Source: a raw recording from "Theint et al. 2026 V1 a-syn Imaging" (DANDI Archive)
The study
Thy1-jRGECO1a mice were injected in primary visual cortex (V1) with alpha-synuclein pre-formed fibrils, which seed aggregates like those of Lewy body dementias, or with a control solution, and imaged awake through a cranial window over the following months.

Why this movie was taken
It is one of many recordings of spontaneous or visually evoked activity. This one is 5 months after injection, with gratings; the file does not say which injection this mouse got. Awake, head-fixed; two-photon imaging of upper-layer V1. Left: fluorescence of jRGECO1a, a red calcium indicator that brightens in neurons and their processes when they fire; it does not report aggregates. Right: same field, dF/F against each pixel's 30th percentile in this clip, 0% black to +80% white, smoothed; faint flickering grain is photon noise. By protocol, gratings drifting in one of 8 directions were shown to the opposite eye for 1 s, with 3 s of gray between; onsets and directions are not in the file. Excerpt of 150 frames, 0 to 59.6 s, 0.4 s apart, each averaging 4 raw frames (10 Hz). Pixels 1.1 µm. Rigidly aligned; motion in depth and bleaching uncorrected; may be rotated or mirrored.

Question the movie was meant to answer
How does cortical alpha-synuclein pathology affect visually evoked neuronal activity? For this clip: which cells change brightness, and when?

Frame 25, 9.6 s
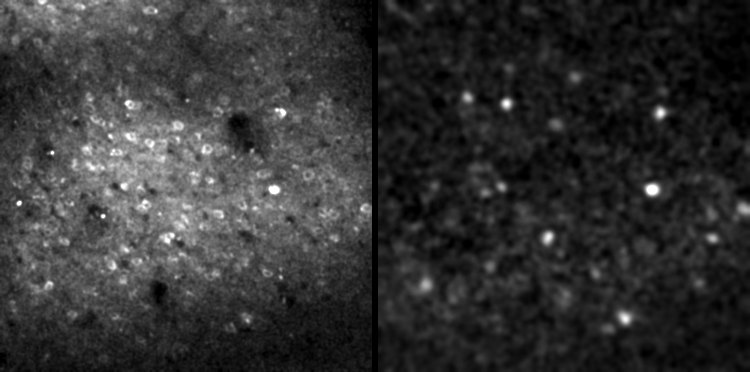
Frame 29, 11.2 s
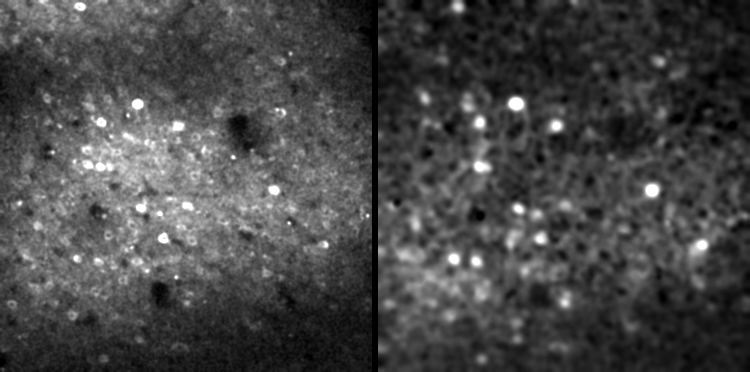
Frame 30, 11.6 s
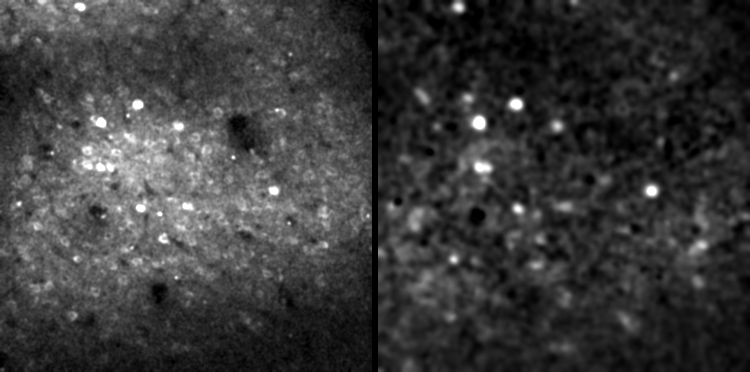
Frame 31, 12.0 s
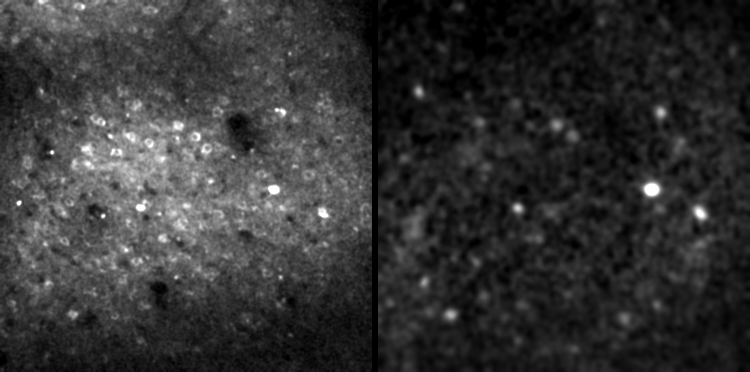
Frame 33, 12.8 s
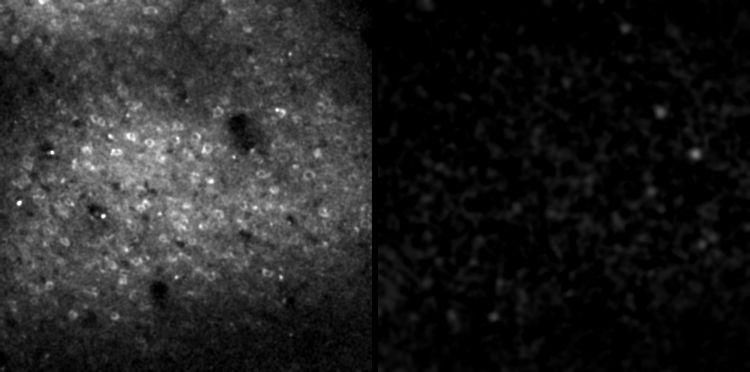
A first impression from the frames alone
Bursts labelled 'spontaneous' cluster about 2.0 to 2.8 s after a beat, so many may be post-grating rebound or OFF responses. My notes called the between-beat bursts spontaneous because they miss the 4 s onsets. Listed against the beats (2, 6, 10 s and on), they are not spread evenly. Those at 8.0, 16.0, 20.0 to 20.4, 28.8, 36.8, 40.0, 44.0 to 44.8, 52.8 and 56.0 s all fall about 2.0 to 2.8 s after the preceding onset. That is 1.0 to 1.8 s after a 1 s grating would end, just after the usual neuropil trough. Few new isolated bursts begin later in the gray period (37.6 s is one). Inference: release from the trough may gate a rebound, or a second set of cells may prefer grating offset or gray. The list is short, was read by eye at 0.4 s sampling, and excludes the response window by definition, so chance clustering is possible.

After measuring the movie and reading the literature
Post-grating burst window fails; one bin stands out
In this one-minute recording of mouse visual cortex, small flashes of cells between gratings do not gather in the 2.0-2.8 s window claimed (77 of 145 gray-period flashes, about what chance gives), although the single 0.4 s step at 2.0 s holds about twice its neighbours' flashes, an excess not repeated in three other mice.

The decisive tests cannot be run: grating times and directions are not in the file, duration was not varied, and only 14 full cycles are in this excerpt. Cause is therefore untested; only timing against the response beat was measured.

The first reader proposed that flashes between grating responses gather 2.0 to 2.8 s after each beat, as a rebound or OFF response would. The scaffold is real: activity follows a 4.0 s beat, with field-wide dimming 1.2 s later. Most listed flashes are real, usually one to three bright cells.

The claimed window is not. Fresh transients were detected in neuropil-subtracted somata without regard to phase. Of 145 onsets from 1.6 to 3.6 s, 77 fell in the window (53%, chance 50%), and it failed at 8 of 8 settings. Late gray was not empty: 20 and 26 onsets at 3.2 and 3.6 s. Display blobs were no more clustered. Listed frames were busier than unlisted ones of the same phase, 2.25 against 1.40, as expected of a list made by eye.

One result goes against a purely chance reading. The single 2.0 s bin held 41 onsets from 38 cells, about twice its neighbours, and beat the other gray bins in 11 of 14 cycles (corrected p about 0.006 to 0.04). It fades at the two strictest settings, where even the beat itself is not significant. Deleting four burst-linked cycles removes it, but few other four-cycle deletions do so, so I no longer count that as strong evidence against it.

It does not generalise here. None of three other grating mice shows the excess at the same delay after the trough, and one shows fewer. A wider post-trough window is raised in one, reversed in one and flat in one. Two black-screen movies show no effect.

A second cell set is not shown: only 3 of 38 cells fire twice in the bin, and low overlap with beat-responsive cells holds for every off-beat window. A classical OFF response would come earlier.

Processing matters. Each 4 s cycle is exactly ten averaged frames, so bin edges are locked to the beat and a brief effect may fall in one bin or split. Clipping at 0% hides weak flashes in the trough and may guide the eye, but the neuropil-subtracted excess persists. Depth motion and arousal in the burst cycles are uncorrected.

The nearest opened paper, PMC4537103, reports delayed V1 reactivation after brief grating flashes, with late LFP not evident above 200 ms. The source paper could not be opened.

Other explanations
1. Weak delayed release or rebound, one bin wide, 2.0 s after the beat. For: 11 of 14 cycles, corrected p about 0.006 to 0.04. Against: 0 of 3 other mice; one is significantly reversed; p above 0.12 at two strict settings; display onsets p=0.56. About 0.35.
2. A second, offset- or gray-preferring cell set. For: within-cell repeats in 2.0-2.8 s, 12 cells of 65 vs null 8.4, at the 95th percentile; low overlap with on-beat cells (4 of 65 vs 21.4). Against: overlap is equally low for all other off-beat windows (3 to 9 vs 17 to 27); only 3 of 38 cells fire twice in the 2.0 s bin (null 2.8). About 0.05.
3. Classical OFF response. Against: the bin is about 1 s after the inferred grating end; OFF responses come within a few hundred ms (established knowledge); nothing is raised at 0.8-1.2 s once the 31-onset burst at 11.2 s is set aside. Needs logged onsets. About 0.03.
4. Motion in depth, arousal or display artefact. For: the frames least like the mean (9.6-11.6, 41.6-42.8 s) coincide with large bursts; the display clips at 0% in the trough. Against: shift (0.19-0.26 px) and image correlation (0.884-0.896) are flat with phase, and neuropil-subtracted traces keep the bin. About 0.07.

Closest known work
PMC4537103 (Funayama 2015; passages opened) is the nearest. Same: awake mouse V1, delayed activity after a grating, starting hundreds of ms later and lasting about 2 s (patch, LFP; two-photon imaging of layer 2/3). Different: brief flashes, late LFP not evident for flashes over 200 ms, orientation-selective; here 1 s drifting gratings with unknown directions. It notes OFF responses as well known and shorter. Left as new, if real: a one-bin excess of sparse onsets 2.0 s after the response to a 1 s grating, in one movie.
PMC5519560 (opened; passages found said nothing about offset): its abstract reports neuropil strongly driven by gratings.
PMC10849505 (not opened): layer 2/3 activity at the time of an omitted stimulus; different paradigm.
PMC8643497 (not opened): cortical dysfunction in an alpha-synuclein model; no offset claim in the abstract opening.

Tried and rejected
Eight detector settings; inverted-trace check; per-cycle circular shuffles; best-bin correction; capped and sign tests; leave-one-out and all four-cycle deletions; power by injection. My first dismissal of the 2.0 s bin, from removing four burst-linked cycles, is withdrawn because that deletion was post hoc and atypical. Low overlap with on-beat cells rejected as evidence, since all off-beat windows show it. Phase CV in other grating movies: 600 p=0.04, 0.008, 0.62; 308 p=0.025, 0.026, 0.004; 122 p=0.38 to 0.95; these show stimulus modulation, not this window. The additive/multiplicative split cannot separate screen light from out-of-focus fluorescence, so stimulus onset was not recovered. Not runnable: logged on/off times, varied duration, directions, running or pupil, full recording.

